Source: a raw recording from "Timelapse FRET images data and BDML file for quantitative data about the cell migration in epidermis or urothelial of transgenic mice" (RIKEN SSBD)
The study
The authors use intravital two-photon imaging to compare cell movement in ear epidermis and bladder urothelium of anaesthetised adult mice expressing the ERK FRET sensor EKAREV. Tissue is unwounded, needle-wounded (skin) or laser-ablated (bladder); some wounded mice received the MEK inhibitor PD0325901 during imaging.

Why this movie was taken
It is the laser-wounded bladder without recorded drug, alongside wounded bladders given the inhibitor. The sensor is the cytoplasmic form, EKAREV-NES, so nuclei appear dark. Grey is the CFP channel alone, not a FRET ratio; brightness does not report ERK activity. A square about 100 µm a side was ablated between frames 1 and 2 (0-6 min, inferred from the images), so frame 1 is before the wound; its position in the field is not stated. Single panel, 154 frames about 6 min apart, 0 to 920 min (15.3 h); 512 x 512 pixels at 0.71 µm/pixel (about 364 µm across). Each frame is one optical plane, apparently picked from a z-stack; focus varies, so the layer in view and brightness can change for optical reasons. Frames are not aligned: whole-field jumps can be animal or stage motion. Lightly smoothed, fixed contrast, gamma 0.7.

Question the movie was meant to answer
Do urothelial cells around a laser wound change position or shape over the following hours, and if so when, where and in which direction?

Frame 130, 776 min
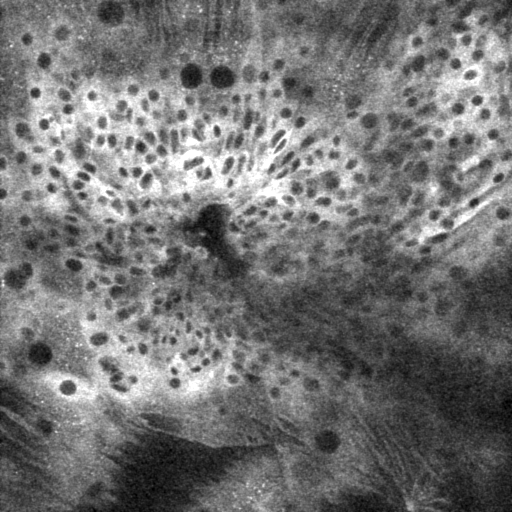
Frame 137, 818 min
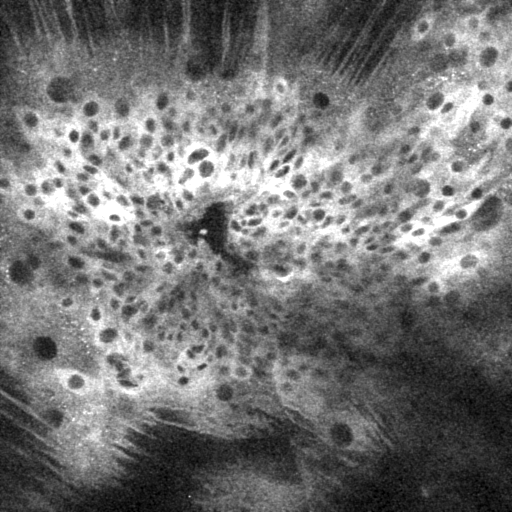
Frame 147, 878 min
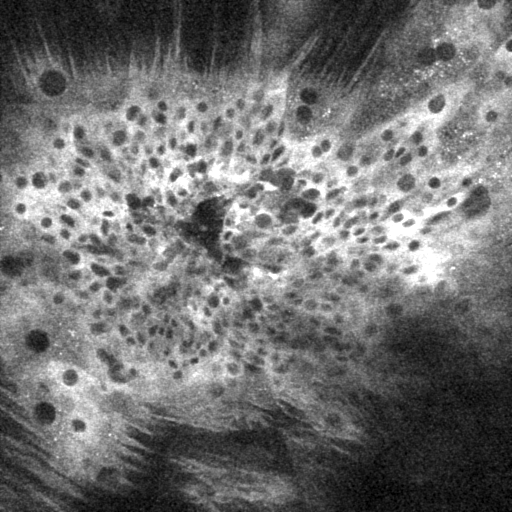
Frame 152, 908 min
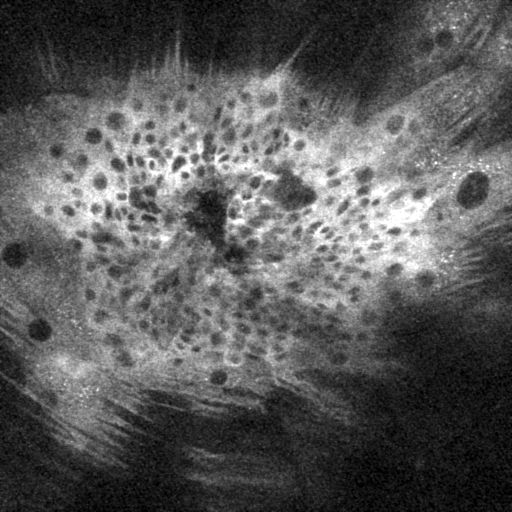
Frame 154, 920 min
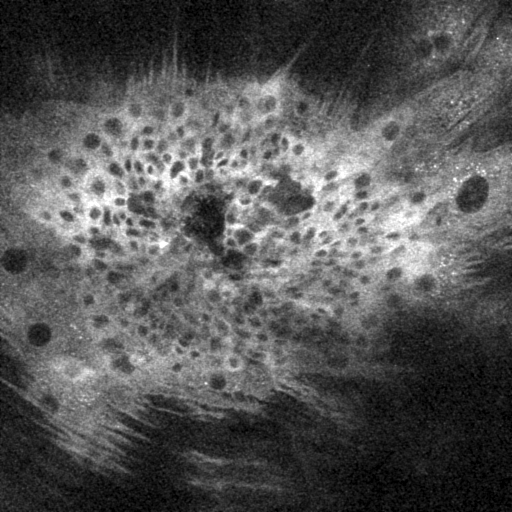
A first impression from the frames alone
Late concentric layering suggests the tissue around the wound forms a mound or thickened collar. Seen: by 812-920 min one plane shows small crowded nuclei around the gap, then fewer and larger nuclei, then streaks and then darkness on several sides. Known: nuclei are larger and sparser toward the umbrella layer, beyond which lies the lumen. Inference: the plane cuts deep layers at the wound and passes out through the luminal surface farther away, so tissue around the wound may bulge toward the lumen or be thicker. This would fit cells having converged without promptly covering the gap. Overall bladder curvature or a tilted sample could give a similar pattern.

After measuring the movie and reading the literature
Late ring pattern is a slanted slice through bladder
Late in this one movie a single optical slice passes from crowded small cells around a bladder wound out to large surface cells and then darkness, so the tissue is probably not flat, but part of the change is a shift in viewing depth and it remains untested whether the wound raised a mound.

Two tests that could decide this, x-z sections and an unwounded bladder, cannot be run: the deposit shows one chosen plane per time, with changing depth. That selection alone could produce much of the late appearance.

By the end of this one movie the slice shows small crowded nuclei beside the shrinking gap, larger and sparser nuclei farther out, then streaks and darkness. Small nuclei lie near the base and large ones in the umbrella layer facing the lumen, and the same group's published method views the wall from outside. The layer reading is therefore plausible: deep tissue at the wound, luminal surface farther away. That the darkness is lumen is inferred.

In frame 154 an edge is found in 20 of 24 sectors, 108-255 um from the gap; four lie in a dark band present since frame 1, leaving 16 of 20, against 6 of 20 in frame 118. Four further sectors are cut by the field border. The lit patch is about as close to the field centre as to the gap. Density falls outward from 32 to 12 nuclei per 10,000 um2, a pattern absent in frame 1 (17 to 24), but the size trend is weak and often not significant.

The pattern is not wholly late: the bottom reached the umbrella layer by about frame 36 while basal-side lines were still in plane at the top. Nor is the edge a fixed tissue margin. In frame 146 it jumps inward and returns in 6 of 6 upper sectors; in frame 124 it does so in 2 of 6. From frame 137 to 154 the upper edges moved in by 3 to more than 63 um, while tissue in the outer upper arc moved a median of 12 um and nearer tissue moved slightly outward. Some inward tissue movement therefore contributes. A change in tissue height would also move the edge, and the record cannot separate it from focus.

Against an ordinary cause, tilt alone cannot end the tissue at both top and bottom, and crowding near the wound also appears in 2 of 3 other wounds, though not before wounding. Against a mound, the encircling border is in 0 of 3 other wounds, all shorter and drug-treated.

I put an obliquely cut, curved or folded wall with a plane moving lumenward at about 60%, and a wound-caused mound or collar at about 30%. The nearest paper opened, PMC5112504, already describes the layers in section; only the opposed edges and crowding around a wound are left as new, with cause untested. The probable source article was not openly available; a review summarising it mentions migration but no mound.

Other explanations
1. Wound-caused mound or thickened collar (about 30%). FOR: basal-like centre with edges in 16 of 20 unconfounded sectors; crowding near the gap, also in 2 of 3 other wounds. AGAINST: encircling border in 0 of 3 others; no z data; depth not fixed. Crowding can also come from lateral convergence, or from a deeper layer being in plane, without a mound.
2. Tilt alone (about 5%). FOR: bottom luminal while top basal in frames 36-112. AGAINST: top and bottom both end late.
3. Lateral contraction drawing the border inward (about 5% as the main cause; a contributor in the upper arc). FOR: outer upper tissue moved a median of 12 um inward by frame 154 (n=39). AGAINST: edges moved 20-60 um in 5 of 6 sectors, and the inner upper tissue moved 2.9 um outward.
4. Shadow. Explains the lower-right sector, dark from frame 3, not the streaked borders.

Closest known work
Nearest opened: PMC5112504 (passages). Same sensor, organ and method; its Figure 2 caption describes xy planes and an xz section with basal, intermediate and umbrella cells told apart by position and nuclear size. Same layer reading; no wound and no late relief in the passages read. What is left as new is only the late edges on opposite sides of one wound and the crowding near it, with cause untested.
PMC6387119 (opened): summarises laser-wounded urothelium migration; thickness or height not mentioned.
PMC4337632 (abstract only): ERK waves at wounded skin.
Searches for thickening or pile-up round wounds gave no matching urothelial result.

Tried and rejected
Blob detection of nuclei: dominated by noise. Size-distance correlation as a wound-centred test: significant in some frames only and matched by other centres. Dark-area fraction as a lumen measure: mixes wound, shadow and lumen. First edge measurement at frame 124: gap position not tracked through a 22-pixel jump; replaced by a check. My earlier statements that the edge moved 27-39 um and that the patch is open to E and W were corrected: the range is 3 to more than 63 um, and E and W are cut by the field border. Tissue templates near the border may follow the border itself.

